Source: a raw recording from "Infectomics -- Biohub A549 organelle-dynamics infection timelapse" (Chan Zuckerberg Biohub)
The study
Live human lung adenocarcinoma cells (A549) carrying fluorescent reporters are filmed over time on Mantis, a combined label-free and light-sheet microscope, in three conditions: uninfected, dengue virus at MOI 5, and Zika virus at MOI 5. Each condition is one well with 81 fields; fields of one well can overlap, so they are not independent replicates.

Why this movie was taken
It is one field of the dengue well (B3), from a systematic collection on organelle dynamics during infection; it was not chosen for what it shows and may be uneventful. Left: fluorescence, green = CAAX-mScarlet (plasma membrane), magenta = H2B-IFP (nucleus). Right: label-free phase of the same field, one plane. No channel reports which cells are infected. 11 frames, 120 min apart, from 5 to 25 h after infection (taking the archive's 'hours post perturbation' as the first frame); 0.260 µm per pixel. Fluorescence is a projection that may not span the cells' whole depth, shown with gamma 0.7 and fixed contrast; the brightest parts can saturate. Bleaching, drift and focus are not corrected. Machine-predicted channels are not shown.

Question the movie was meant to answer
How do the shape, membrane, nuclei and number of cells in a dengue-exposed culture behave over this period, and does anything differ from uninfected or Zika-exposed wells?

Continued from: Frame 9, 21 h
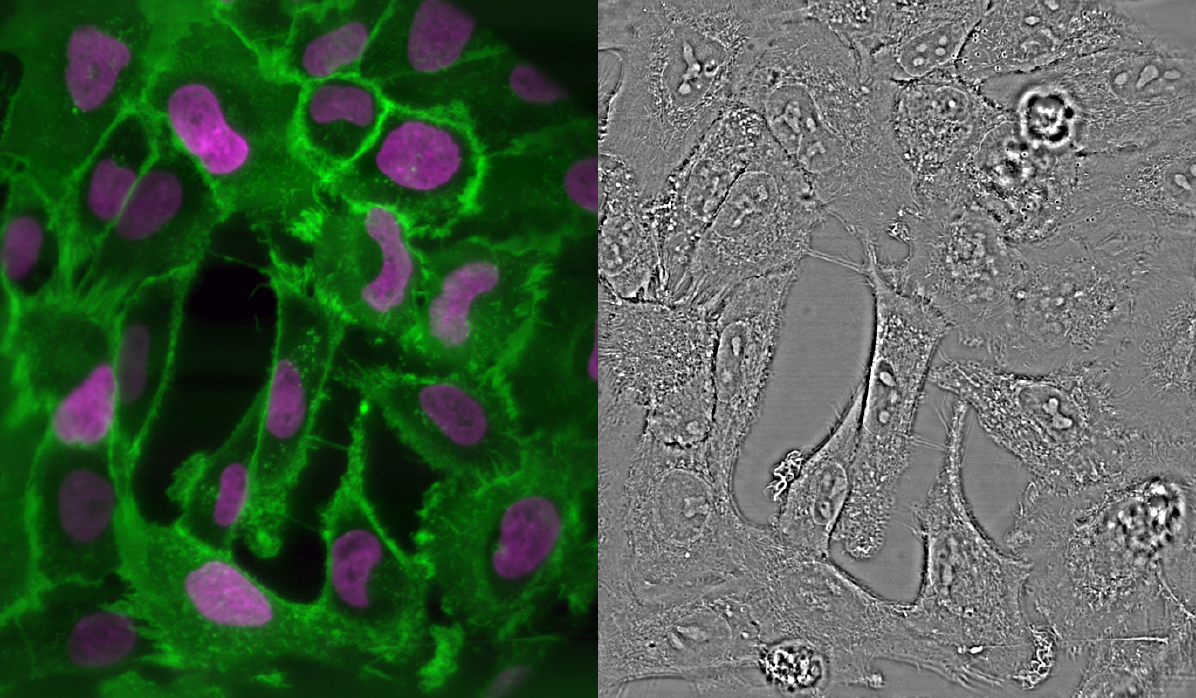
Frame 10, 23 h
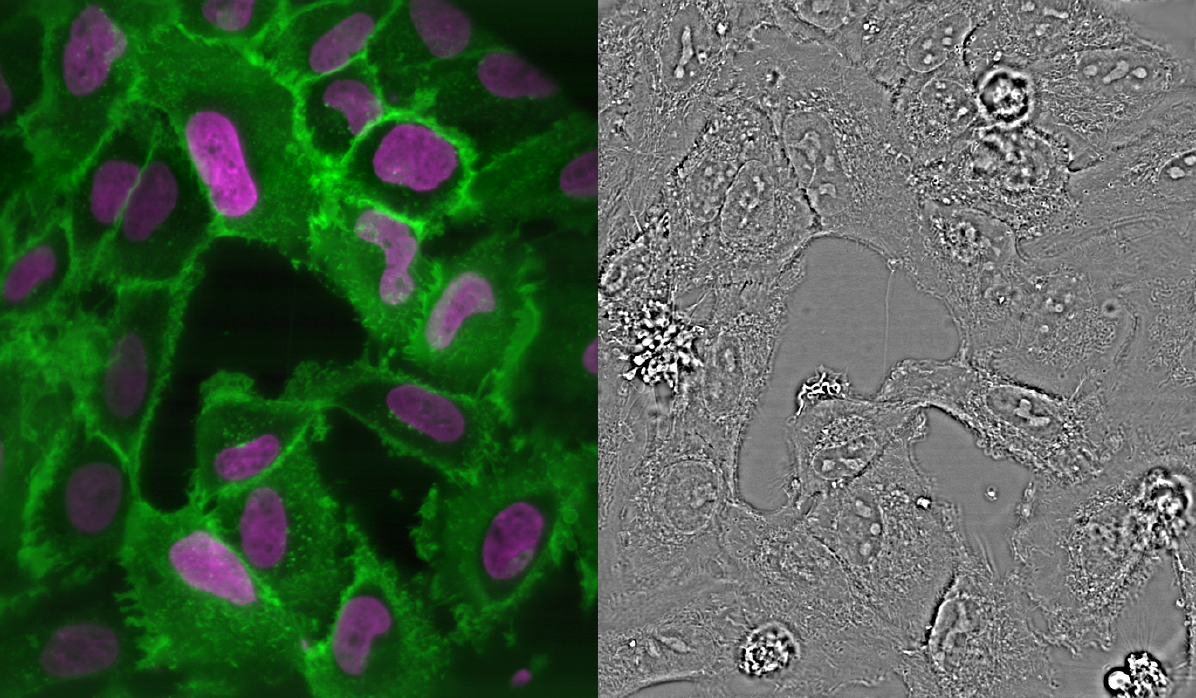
The motile cells have left the upper gap and regrouped below, and the main opening has begun to widen again. The puncta-bearing cell has shortened and spread against the lower sheet, its puncta now beside the nucleus, and left only a faint retraction fibre across the space. Its smaller neighbour has swung its ruffle upward, while the cell to its side extends a ruffled arm that meets it and splits the gap in two. The notched-nucleus cell has withdrawn its tail and moved away, so adhesion release again accompanies repolarisation.

In the sheet opposite, a bright nucleus has left its place and a berry-like cluster of refractile lobes with hazy CAAX signal lies close by. This need not be its death: no condensed H2B is seen, and bright H2B now grazes the field's border about 25 µm away, so the cell may have crawled there. The cluster could be another blebbing cell, drifting remains or dense ruffles.

Another refractile body with a small H2B clump, probably apoptotic, has appeared near the lower edge. Near it, one spread cell's nucleus has become smaller with coarser H2B, possibly entering prophase. The timing would allow a dengue effect, but infection remains unmarked and most cells stay spread.

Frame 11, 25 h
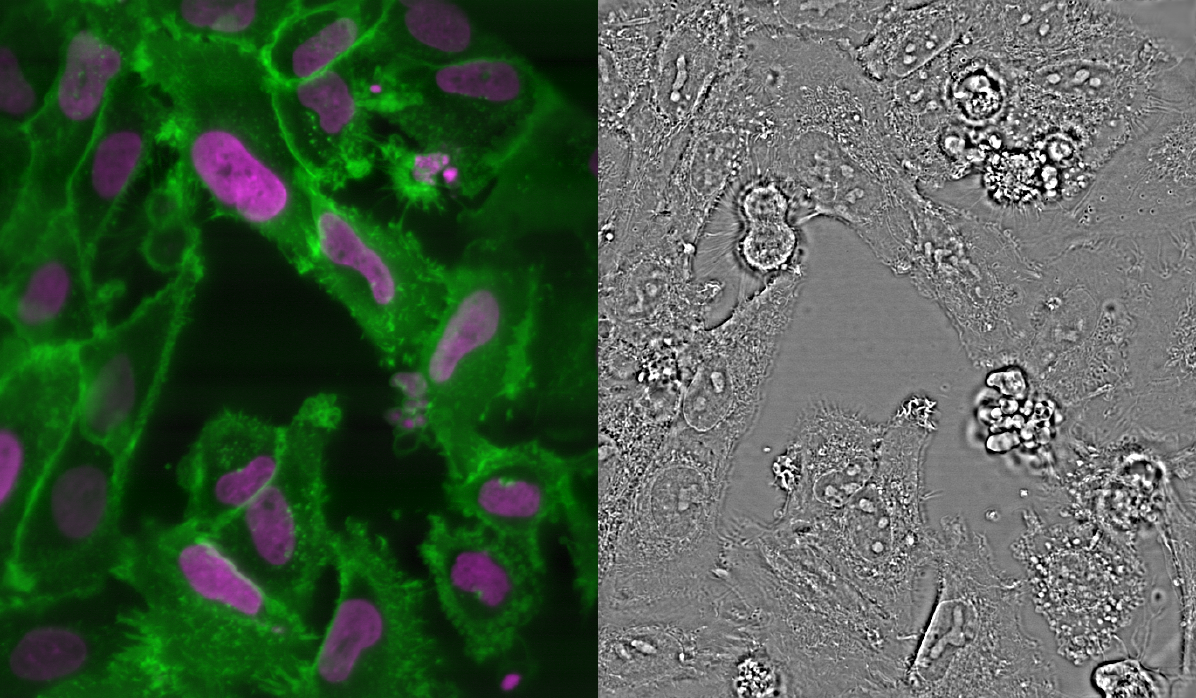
Two cells have probably died by apoptosis. In the upper sheet, the cell with a large, intact nucleus and coarse remnant material over it has collapsed into blebs with fragmented, condensed H2B, its spikes probably retraction fibres. Beside the gap, apoptotic bodies containing H2B lie where the arm-bearing cell's nucleus was; that cell is gone and the two openings have merged into a wider one.

Near the lower sheet, the nucleus with coarsened H2B at 23 h has been replaced by two small nuclei with matching H2B, so that cell has probably divided. One presumed daughter is packed with refractile granules.

Across the gap, one of the paired cells is probably completing cytokinesis: it has become two rounded, touching lobes with a narrow waist and radiating retraction fibres. H2B is faint, probably because the chromatin lies above the projection, but each lobe holds one small, separate patch, as expected for segregated chromosomes and unlike scattered apoptotic fragments. Farther along that sheet, a bright nucleus stands at the field's border, so the one missing at 23 h may have moved rather than died.

Division and death therefore run side by side. Death may be increasing, and dengue could contribute, but unmarked infection and so few cells cannot show it.

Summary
A549 cells move by coupling actin-driven protrusion at the front to adhesion release at the rear, while contact with neighbours redirects polarity. CAAX-mScarlet shows the membrane side of this cycle, and H2B-IFP shows nuclei being carried and bent. At 5 h about half the field was open. From 7 to 13 h cells on one side advanced behind ruffles and left retraction fibres, while the facing sheet held a mostly smooth, probably tensioned edge. Open space fell to under a tenth of the field by 21 h despite repeated reversals, then widened to about an eighth by 25 h as cells regrouped and one beside the gap died.

Divisions were inferred at 17, 21 and 25 h from paired nuclei with matching H2B, the last two after chromatin coarsened at 19 and 23 h; a two-lobed cell at 25 h, with one H2B patch per lobe, is probably in cytokinesis. Probable apoptosis appeared at 11 h, perhaps 15 h, and in two cells at 25 h. Most cells remained spread, with intact nuclei.

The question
The movie answers this partly. In this dengue-exposed field, shapes stayed motile and reversible throughout (5–25 h), there was no general membrane loss, division continued (17–25 h) and death was scattered (11, 25 h). Visible nuclei rose from roughly 13 at 5 h to 22 at 25 h, but migration and changing projection depth contribute, so this does not measure proliferation.

Other fields give a limited comparison. Dense refractile remains grew from about 370 to 1,480 µm² here, and late growth also occurred in a second dengue field and one Zika field, whereas three uninfected fields showed none of comparable contrast; they kept moving and filling space. More death with virus is therefore suggested, but not a difference between dengue and Zika: each condition is one well, infection is unmarked, and this field already held remains at 5 h. In other work, dengue-infected A549 cells show a stress response by 24 h (PMC2045667), so the timing is compatible.

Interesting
1. Dense bodies travel with living cells whose nuclei look intact (9–23 h). One contains H2B (11, 13 h), and another began apart from the nucleus it later covered (13, 15 h), so neighbours probably engulf or carry apoptotic remains. The cell under the second body died by 25 h; whether these are linked is unknown. A pH-sensitive label on dying cells, z-stacks and viral antigen staining would test it.

2. Nuclei become notched or strongly curved (13–25 h). Stretching explains some, since one smoothed again by 9 h; the most curved pair (21 h) followed division. Strongly curved or lobed nuclei are also common in the Zika field by 25 h, but scarce in the uninfected fields and the second dengue field. Flavivirus replication compartments gather beside the nucleus, rising from about 16 h in Zika-infected HeLa cells (PMC10754076), and might press on it. Confidence is low; lamin, centrosome and dengue NS3 imaging, with myosin inhibition, would separate these.

3. At 25 h a small cell near the lower sheet, probably a new daughter, contains many round, refractile granules. Lipid droplets, vacuoles or digested remains are possible; dengue reduces lipid droplet volume in other cells (PMC3185800), so droplets would not be a simple viral sign. Lipid and lysosome dyes followed by double-stranded RNA staining would identify them.

